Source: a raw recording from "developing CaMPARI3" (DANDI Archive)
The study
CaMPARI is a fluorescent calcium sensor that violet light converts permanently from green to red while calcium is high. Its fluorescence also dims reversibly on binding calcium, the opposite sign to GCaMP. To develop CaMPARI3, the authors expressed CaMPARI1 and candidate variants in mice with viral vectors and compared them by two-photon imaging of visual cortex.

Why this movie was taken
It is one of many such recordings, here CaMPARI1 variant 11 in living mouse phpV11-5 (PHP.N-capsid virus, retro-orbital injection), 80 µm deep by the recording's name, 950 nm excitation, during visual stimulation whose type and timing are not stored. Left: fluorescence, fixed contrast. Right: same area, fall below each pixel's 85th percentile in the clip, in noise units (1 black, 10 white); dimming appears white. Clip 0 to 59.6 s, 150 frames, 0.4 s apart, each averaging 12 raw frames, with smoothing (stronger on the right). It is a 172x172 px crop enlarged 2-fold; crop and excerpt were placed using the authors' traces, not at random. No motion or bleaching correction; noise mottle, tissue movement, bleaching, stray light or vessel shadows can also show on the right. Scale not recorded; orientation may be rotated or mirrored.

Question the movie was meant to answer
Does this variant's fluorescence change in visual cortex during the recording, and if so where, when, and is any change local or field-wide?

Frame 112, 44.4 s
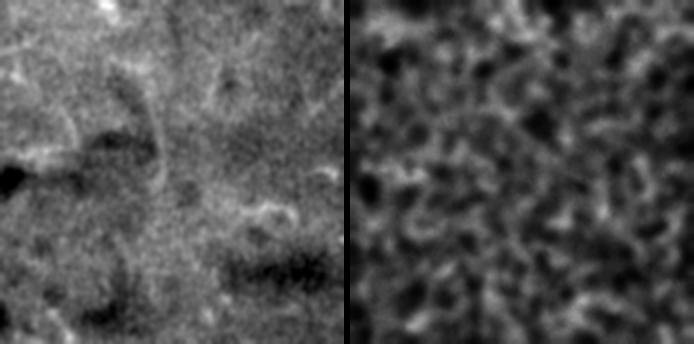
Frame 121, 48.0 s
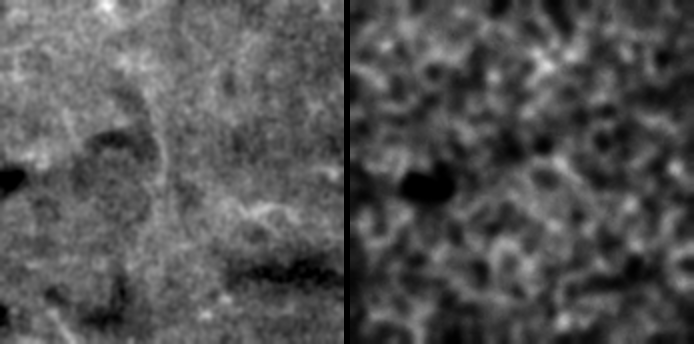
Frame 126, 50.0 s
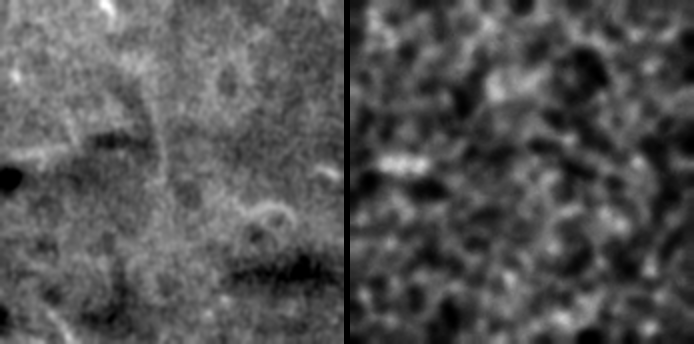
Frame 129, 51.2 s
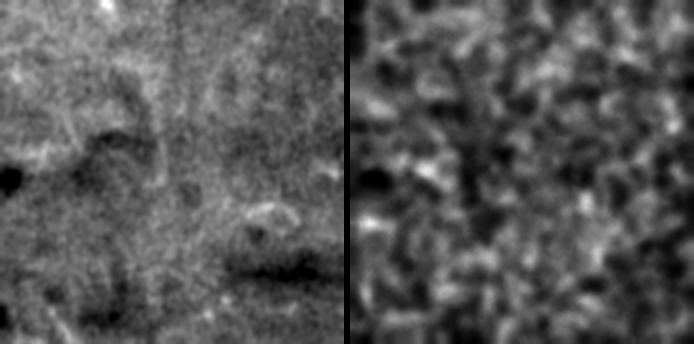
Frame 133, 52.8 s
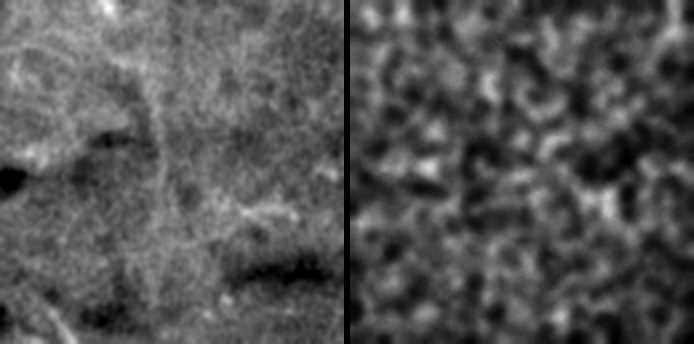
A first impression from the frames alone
A slow brightening travels along a vessel-like band, with a sign opposite to a calcium rise. Seen: an area inside or beside the dark band brightens from about 45.2 s, appears as a dark column on the dimming map at 45.6 s, becomes a solid near-bright oval nearer the wedge at 47.6 to 48.0 s, and is nearly gone at 49.2 s; the notes put its peak at 8 to 9% above its usual share of the field. Established: red cells in freely flowing capillaries normally cross a short segment in well under a second. Inference: a seconds-long passage suggests very slow flow, a white cell or plug with a red-cell-poor stretch beside it, or a travelling narrowing, rather than an ordinary gap in flowing blood. A fall of calcium in a neighbouring process is possible but should follow that process rather than the band.

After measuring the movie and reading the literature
A slow bright patch along a dark vessel-like band
For about four seconds a small patch of a dark, probably vascular, streak in living mouse cortex became brighter, first at one end and then further along, which could be a slow cell or a change in the blood but was seen only once and its cause is untested.

One brightening event, in one of six movies, is the whole evidence. The tests that would settle its cause (plasma or white-cell label, full-rate line scans, a z-stack) cannot be run on this file.

In mouse visual cortex expressing a sensor that dims when calcium rises, a dim band joins an arched dark profile to a black wedge. From about 45 s part of it brightened for some four seconds. The event is real: its space-time cluster holds 1,431 voxels, against at most 301 for any other mid-clip brightening in six movies. Absolute signal rises while the surround is steady, and shifts stay within 0.15 px there. It stands out by size and duration; by peak, margins over other pixels are small on some noise scales.

The upper part peaks at 46.4 s and the lower at 48.0 s. Peak time runs from the arch side to the wedge side, and one static site fits poorly, but two fixed sites lit in turn fit as well as a moving patch and the centroid jumps. "Steps along the band" is safe; "travels slowly" is not proved. No such steps recur in the band.

The patch partly fills the darkness of the band without displacing it, and absolute brightening follows darkness more than at other frames. That fits changed contents of, or shadow from, a slow small vessel: a white cell, plug or red-cell-poor stretch. Rolling white cells stay in one plane 2.3-20 s and most capillary stalls last under 8 s. I put this at 45%. Nothing proves that the band is a vessel, and missing red cells alone need not brighten an unlabelled lumen.

A calcium fall is the main rival, 28%. The event matches the size of calcium-direction dimmings elsewhere, and this site was not quiet: the oval dimmed 2.5% about 7 s earlier and the column 3.3% afterwards. Against it, the adjoining bright process does not follow the event and no other site in five movies brightens comparably. Axial deformation near a vessel, known to brighten signals, stays possible at 17%.

Frame averaging and smoothing cannot create this event, though they blur its step; the excerpt was selected for a dip, so no rate follows. The record does not mention it, and no source paper was found. The nearest paper opened, on labelled rolling leukocytes, has the same time scale; what is left as new is only the sign in this sensor, seen once. The practical point is a caution: a brightening on a dark band need not be a calcium fall.

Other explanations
1. Transient fall of calcium in a neurite, glial process or out-of-focus cell on the band, about 28%. For: the sensor brightens when calcium falls; the event's size and length match the calcium-direction dimmings at other sites (1,129-1,989 voxels in 4 other movies); the oval dimmed 2.5% about 7 s earlier and the column dipped 3.3% afterwards, so calcium-like changes of both signs may occur there; a thin bright process points at the column. Against: that process does not follow the event (at most 2.0%, 1.5 sd; correlation with the column 0.21); no comparable brightening at any site in 5 other movies; the trace is near baseline just before the rise.

2. Local narrowing or axial tissue deformation, about 17%. For: vessel-driven deformation can brighten two-photon signals (PMC12119086); no z-stack. Against: no in-plane shift, no displacement of the trough, no matching change in arch or wedge area. An axial change confined to the band would escape.

3. Two independent local fluctuations, about 8%. For: two fixed sites fit as well; no lagged relation outside the event. Against: adjacent, 1.6 s apart, and joined as one cluster.

4. Noise, whole-field motion, bleaching or display, about 2%.

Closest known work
Nearest: PMC9128835 (opened): labelled leukocytes in mouse cortical vessels; rolling cells stay in one plane 2.3-20 s, and cells deform to fit capillaries. Same: seconds-long, moving along a vessel. Differs: labelled cells, rolling described in a stroke model, no brightening of an unlabelled band. Left as new: only the sign and the setting, once.

PMC12119086 (opened): in GFP mice, haemodynamic occlusion and vessel-driven deformation change two-photon fluorescence, including increases. Same: non-calcium brightening from vessels. Differs: population responses at locomotion and stimuli, not a patch stepping along one band.

PMC10495839 (opened): most capillary stalls last under 8 s. Differs: plasma dye, stationary stall.

PMC12340613 (opened): brief capillary stalls in awake mice, with oxygen readout. Differs: intravascular probe.

PMC9871923 (opened): CaMPARI1 dynamic recording in V1; dimming only in passages read.

PMC10902105 (opened): shadow imaging review; no match for blood, vessel or leukocyte.

PMC6501506 (capillary stalls): could not be opened.

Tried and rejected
Movement: no effect. Renormalisation: raw units rise too. Masks chosen from the event: replaced by a cluster test across six movies. Smooth travel against two sites: not separable. Repeated column-to-oval steps: none. Enrichment of fluctuations in the band: looked strong with a 300-unit offset but is modest and offset-dependent, so only weak support. Division by a dark baseline: absolute change still follows darkness. The bright process as the carrier: does not follow. My first statement that the trace was flat before and after was wrong (dips at frames 103 and 129) and is corrected.

PROCESSING AND EXCERPT. Averaging 12 frames plus 0.4 s smoothing cannot make a 4 s event or its 1.6 s delay, but it hides red-cell flow, blurs the step, and could merge two short events. The excerpt was chosen for a dip in the authors' traces, not for brightening, so it gives no rate. The event itself was picked by eye from one movie. Detector offset is unknown (display floor 314; wedge core 71% clipped), so the true fractional change may exceed 6% and wedge changes could be hidden.

